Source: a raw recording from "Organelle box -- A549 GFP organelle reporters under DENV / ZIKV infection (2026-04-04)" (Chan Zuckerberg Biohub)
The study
Live A549 human lung adenocarcinoma cells, each well carrying one GFP-tagged organelle marker, were imaged in 3D on a spinning-disk confocal under three conditions: uninfected, Dengue virus or Zika virus. The GOLGA2 line has two wells per condition, with 18 fields per condition.

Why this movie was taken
It is one uninfected control field (well B1), a baseline for the infected wells; it was not chosen for what it shows. Left panel: GFP-tagged GOLGA2, a Golgi apparatus marker, as a maximum projection that may not span the cells' whole depth, reduced in size, with gamma 0.7 and fixed contrast; the brightest parts can saturate. Right panel: label-free phase of the same field, one plane, reconstructed from brightfield. Scale 0.352 µm per pixel. There are only 5 frames, at 0, 6, 12, 18 and 24 h after the first; filming began a few hours after virus was added to the infected wells. Cells can move, divide or detach unseen between frames. No nuclear, membrane or infection channel is shown, and bleaching, drift and focus are uncorrected.

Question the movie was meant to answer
Without virus, what do the shape, position and brightness of the Golgi signal, and the number and form of the cells, do over 24 h?

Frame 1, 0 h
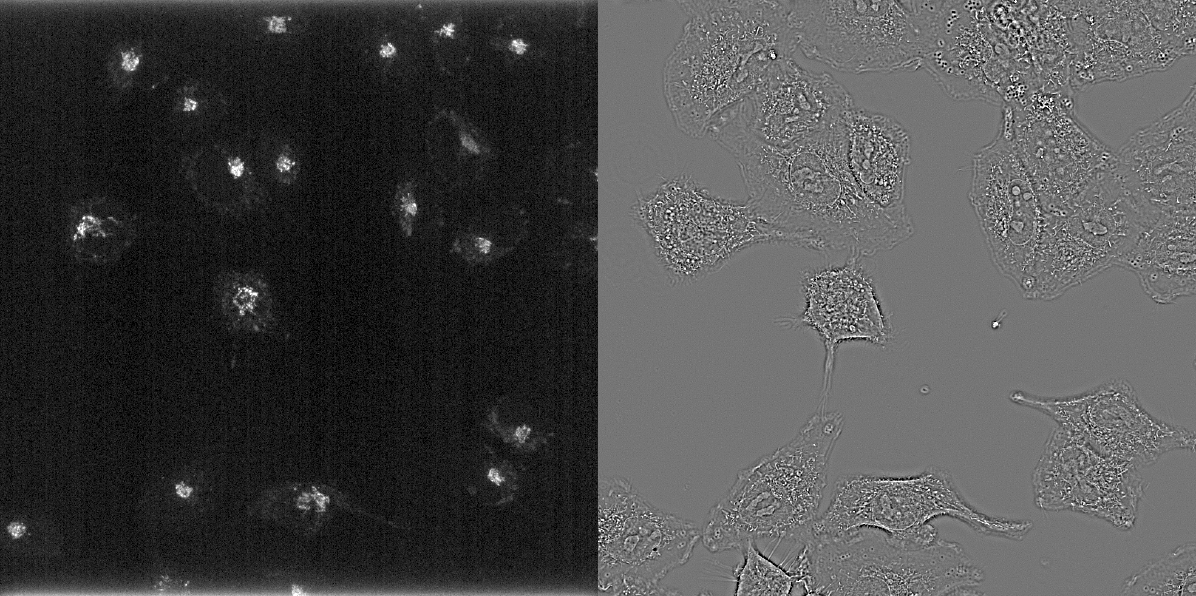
These are A549 cells, an epithelial-like lung cancer line, and GFP-GOLGA2 (GM130) marks their Golgi. GM130 is a matrix protein on the cis face, where cargo arrives from the ER; from other work, it helps tether incoming vesicles and link stacks into a ribbon. Dynein-driven transport along microtubules normally gathers that ribbon near the centrosome, beside the nucleus, and the ribbon comes apart and reforms at each division. Dengue and Zika virions bud into the ER and mature through the Golgi, so this uninfected field sets the baseline for how much Golgi shape, position and brightness vary without virus.

At the start, the cells look to be in interphase: none is rounded for mitosis, and most hold one compact, granular GM130 cluster, next to the nucleus where phase shows it. The ribbon is not uniform, though. The small, isolated cell below the upper-left island has an open ring of puncta, the tailed cell beside that island has a more spread, branching Golgi, and the tailed cell in the lower group has a branched one too. These three Golgi cover 61-66 µm² in projection, about twice the typical 30 µm². Fainter signal around some nuclei is probably non-Golgi GM130 or small peripheral elements. Cells in islands lie flat with broad, thin margins, whereas several at the edges or alone extend tails and thin fibres, suggesting motility. Cells cover only about 60% of the substrate, which leaves room to spread and divide.

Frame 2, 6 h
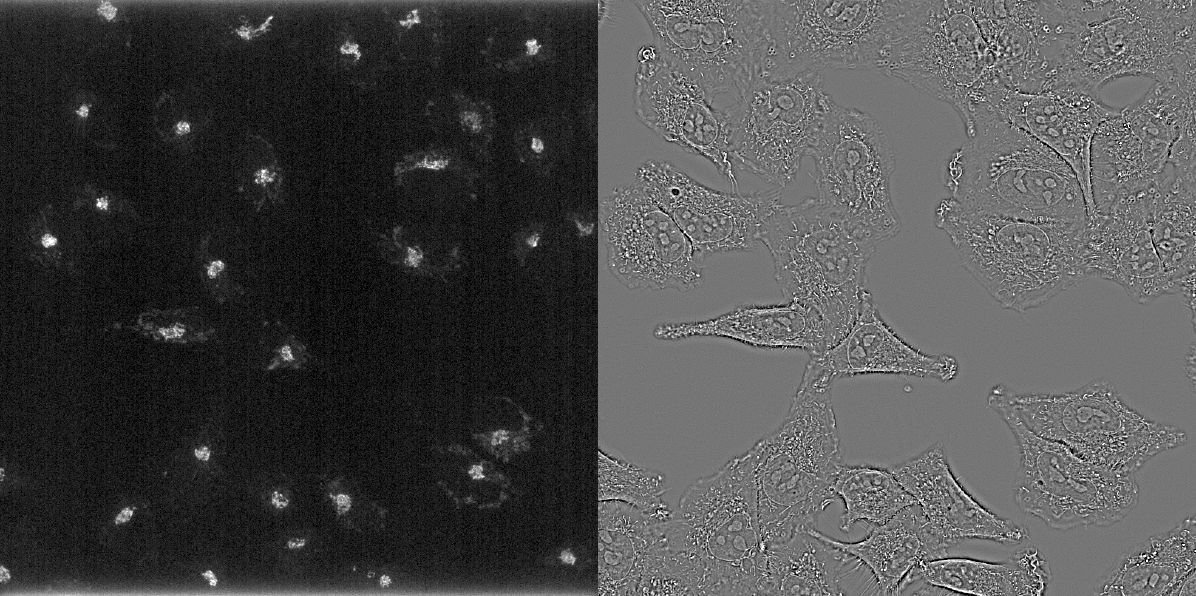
The population has grown and rearranged, most likely by division plus migration: GM130 clusters rise from about 22 to about 30, although some cells may have crawled in from outside. The tailed cell beside the upper-left island is replaced by two closely apposed cells, and the isolated cell with the ring-like Golgi by two tapered ones. These are probably daughter pairs. The tailed cell of the lower group has likewise given way to a group of smaller, abutting cells, less certainly its daughters. Mitosis itself fell between frames, but each of these cells already has its own Golgi cluster, so the ribbon apparently reassembles within hours. Those three parents had the largest and most open Golgi at 0 h, about twice the typical area, and no clearly resolved cluster now exceeds about 41 µm². That fits cells that were late in their cycle, when the ribbon unlinks in G2 [PMC9263219], though the link is a guess.

Shape still varies: the elongated presumed daughter has a stretched Golgi along its long axis, while the flat cells keep compact ones. The lower-right pair stays in place, undivided, with compact bright cores and faint arcs like those it had at 0 h. Faint signal around several nuclei now resolves into thread-like arcs, favouring a membrane-bound source over diffuse cytosolic GM130, though autofluorescent organelles are possible. Uninfected cells thus remodel their Golgi substantially.

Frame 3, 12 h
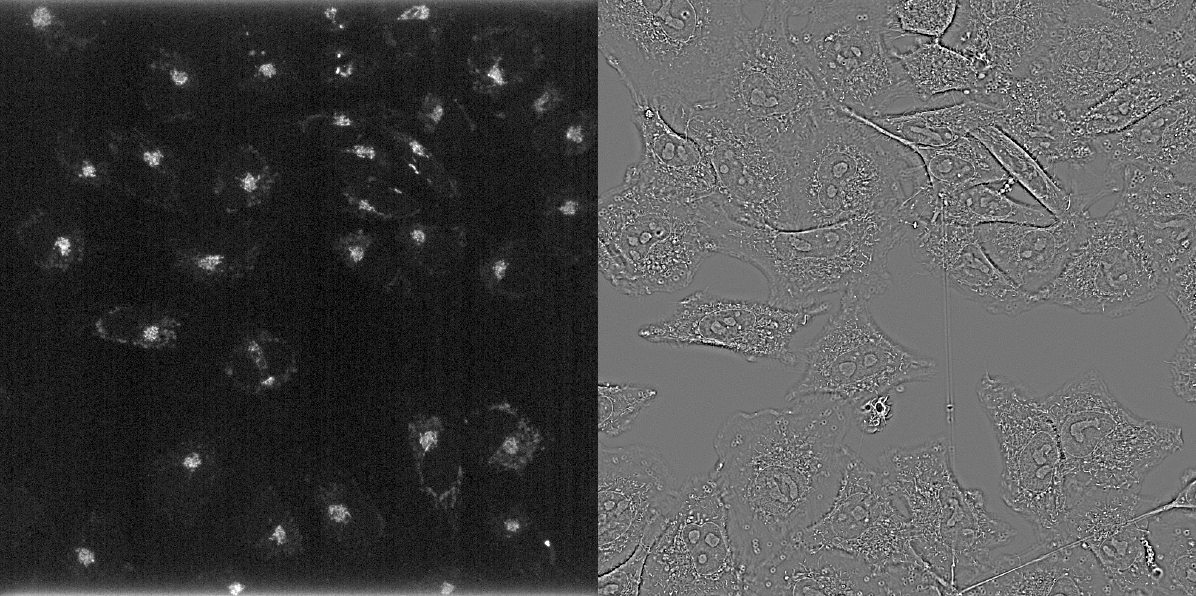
The cells are closing the open substrate by spreading and migrating, with cover rising from about 73% to 86% while GM130 clusters go only from about 30 to about 34. Division is nevertheless under way. At the top, two thick, contracted cells meet at a narrow neck, probably late in cytokinesis, and each holds two GM130 pieces: a larger one farther away and a small bright one close to the neck. From other work, the Golgi reforms in telophase as a larger ribbon at the centrosome and a smaller one near the midbody, which later fuse [PMC4679863]; no midbody marker confirms that here. The upper islands have joined through a knot of narrow, overlapping cells, whose small Golgi elements tend to line up along the cell axis. Long thin fibres span the gap below to the lower group, probably left by cells that crawled or pulled apart, though intercellular bridges are possible.

Golgi form can reverse. The elongated presumed daughter has regathered its stretched Golgi into a compact cluster with a fainter arc curving away from it, while its flattening sibling now carries a strip of GM130 inside a ring of puncta. Two round bodies flank that strip in phase; at about 5 µm they are nucleoli of one nucleus, so the strip probably runs over or under it. The lower-right pair is still undivided, with compact bright cores and wider faint arcs. A shrunken, granular body lacking GM130 near the sibling is probably a dead cell's remains.

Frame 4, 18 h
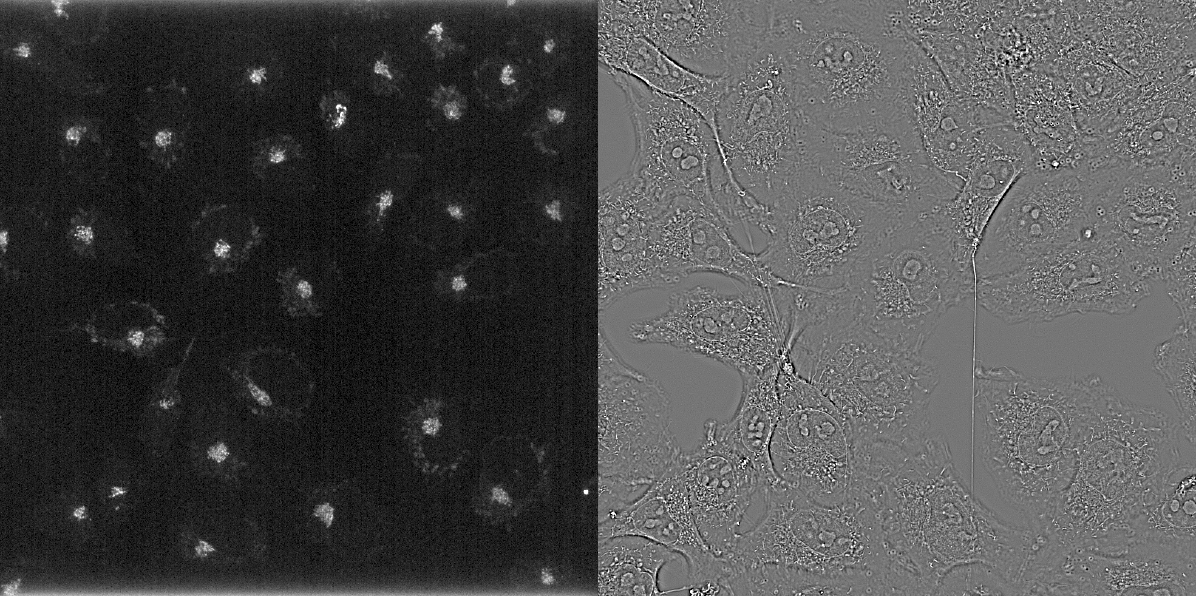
The population has stopped gaining cells but keeps spreading and rearranging: GM130 clusters stay near 34, so any divisions were roughly offset by loss or exit, while cover rises from about 86% to 93%. The knot of narrow cells has loosened, and its stacked, axis-aligned Golgi elements have given way to well-separated, mostly compact clusters, suggesting that Golgi shape follows cell shape. The contracted pair above it can no longer be recognised, as expected if the daughters have respread. A single long fibre, about 90 µm, runs straight from a narrow cell toward the lower group; it could be a retraction fibre or a persisting bridge, and the frame does not decide. Cells have also joined the upper and lower groups on the left, where a new spindle-shaped cell carries GM130 signal into its tapered process.

The lower-right pair remains undivided and keeps the arrangement it has had since the start: one compact bright core per cell, 6-8 µm long, with faint arcs around it. The arcs vary in extent while the ribbon core does not visibly open, so they may be a separate pool of GM130, peripheral elements or background rather than unlinked ribbon. The sibling with the strip now has it along one side of a faint ring. One upper cell has bright, beaded GM130, the brightest Golgi in this frame but no brighter than the brightest at 0 h; it could be one of the recent daughters, which is a guess.

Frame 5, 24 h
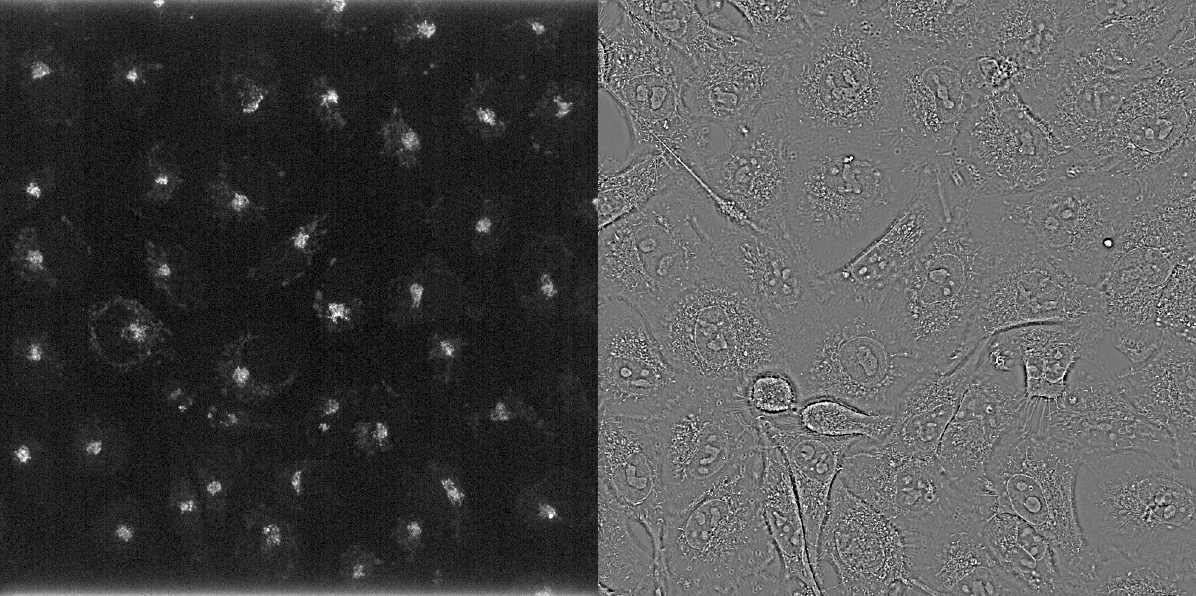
The population is growing again and nearing confluence: GM130 clusters rise from about 34 to about 42, and flat cells now cover nearly all of the remaining gaps, although some may have entered from outside. Two neighbouring cells left of the lower centre, one round and one tapering, look like daughters just after mitosis, with the tapered one respreading first. Each holds only small, dim, separated GM130 pieces, unlike the compact clusters around them. That fits a ribbon still reassembling; from other work, each daughter's Golgi first forms as two pieces on opposite sides of the nucleus that later fuse [PMC4679863]. Division itself went unseen, so two rounded, detaching cells remain possible.

The flat sibling that carried the strip, if correctly followed, has gathered it into a compact cluster beside its single oval nucleus, with faint arcs continuing around the nucleus. The strip was therefore a passing form of an interphase Golgi. The long fibre is gone, while a contracted cell on the right trails a fan of retraction fibres. Most Golgi stay compact after 24 h, so in infected wells isolated fragmented or ring-like Golgi alone would not indicate infection.

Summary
In these uninfected A549 cells, GM130 mostly marks one compact Golgi ribbon beside each nucleus. From other work, GM130 helps tether vesicles and link stacks, while dynein gathers the ribbon near the centrosome. The movie shows that this organization is kept but continually remodelled. At 0 h, flat islands and motile single cells held about 22 GM130 clusters, and three cells had open or branching Golgi about twice the typical area. By 6 h there were about 30; two of those three cells had been replaced by probable daughter pairs and the third by a group of smaller cells. At 12 h (about 34), islands had merged through a knot of narrow cells with small, axis-aligned Golgi elements, and a contracted pair joined at a neck held two GM130 pieces per cell, as expected late in cytokinesis [PMC4679863]. At 18 h the number was unchanged, but the knot had loosened and compact clusters had returned there. By 24 h, about 42 clusters lay in a nearly confluent sheet, and a rounded and a tapering neighbour, possibly new daughters, held small separate pieces. Division and migration probably both contributed to the rise.

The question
Partly answered. Most Golgi stay compact and juxtanuclear at all five times, while a minority form rings, strips or stretched elements that can regather. The typical cluster becomes smaller and dimmer: median area falls from about 30 to 24 µm², median peak by about a fifth and median summed signal by about a third from 0 to 24 h, most of it by 12 h. Division into smaller cells could explain part of this, but bleaching and focus are uncorrected, and of two other uninfected fields one shows a similar fall and one almost none. Clusters nearly double from 0 to 24 h, with a plateau between 12 and 18 h, and cell cover rises from about 60% to nearly complete. The 6 h gaps hide divisions and make identities uncertain. One field cannot define the baseline or show any virus effect.

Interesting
1. The elongated presumed daughter, if correctly followed, keeps a compact Golgi while its faint arc (12 h) becomes a ring around the nucleus (18 and 24 h). The ring may be peripheral cis-Golgi elements, tagged GM130 on ER or nuclear envelope, or background: another uninfected field has cells with a very faint ring and no bright cluster. The ring is clear; its identity is not. Co-labelling giantin, an ER marker and lamin, beside endogenous GM130 and untagged cells, would decide.

2. The contracted pair at 12 h holds a larger GM130 piece away from the neck and a smaller one beside it in each cell, matching the two-piece Golgi known from telophase. I am moderately confident, since no midbody or DNA marker is shown. By contrast, the lower-right pair keeps compact cores and varying faint arcs from 0 to 18 h, so it gives no evidence for ribbon opening outside mitosis. Imaging every 10 minutes with DNA and centrosome markers would test both.

3. Golgi elements align with narrow cells in the knot at 12 h, and compact clusters occupy that region at 18 h. Cell shape may set Golgi shape by steering microtubules, but cells were not individually tracked, so confidence is low. Micropatterned narrow and wide cells, with and without nocodazole, would test this.

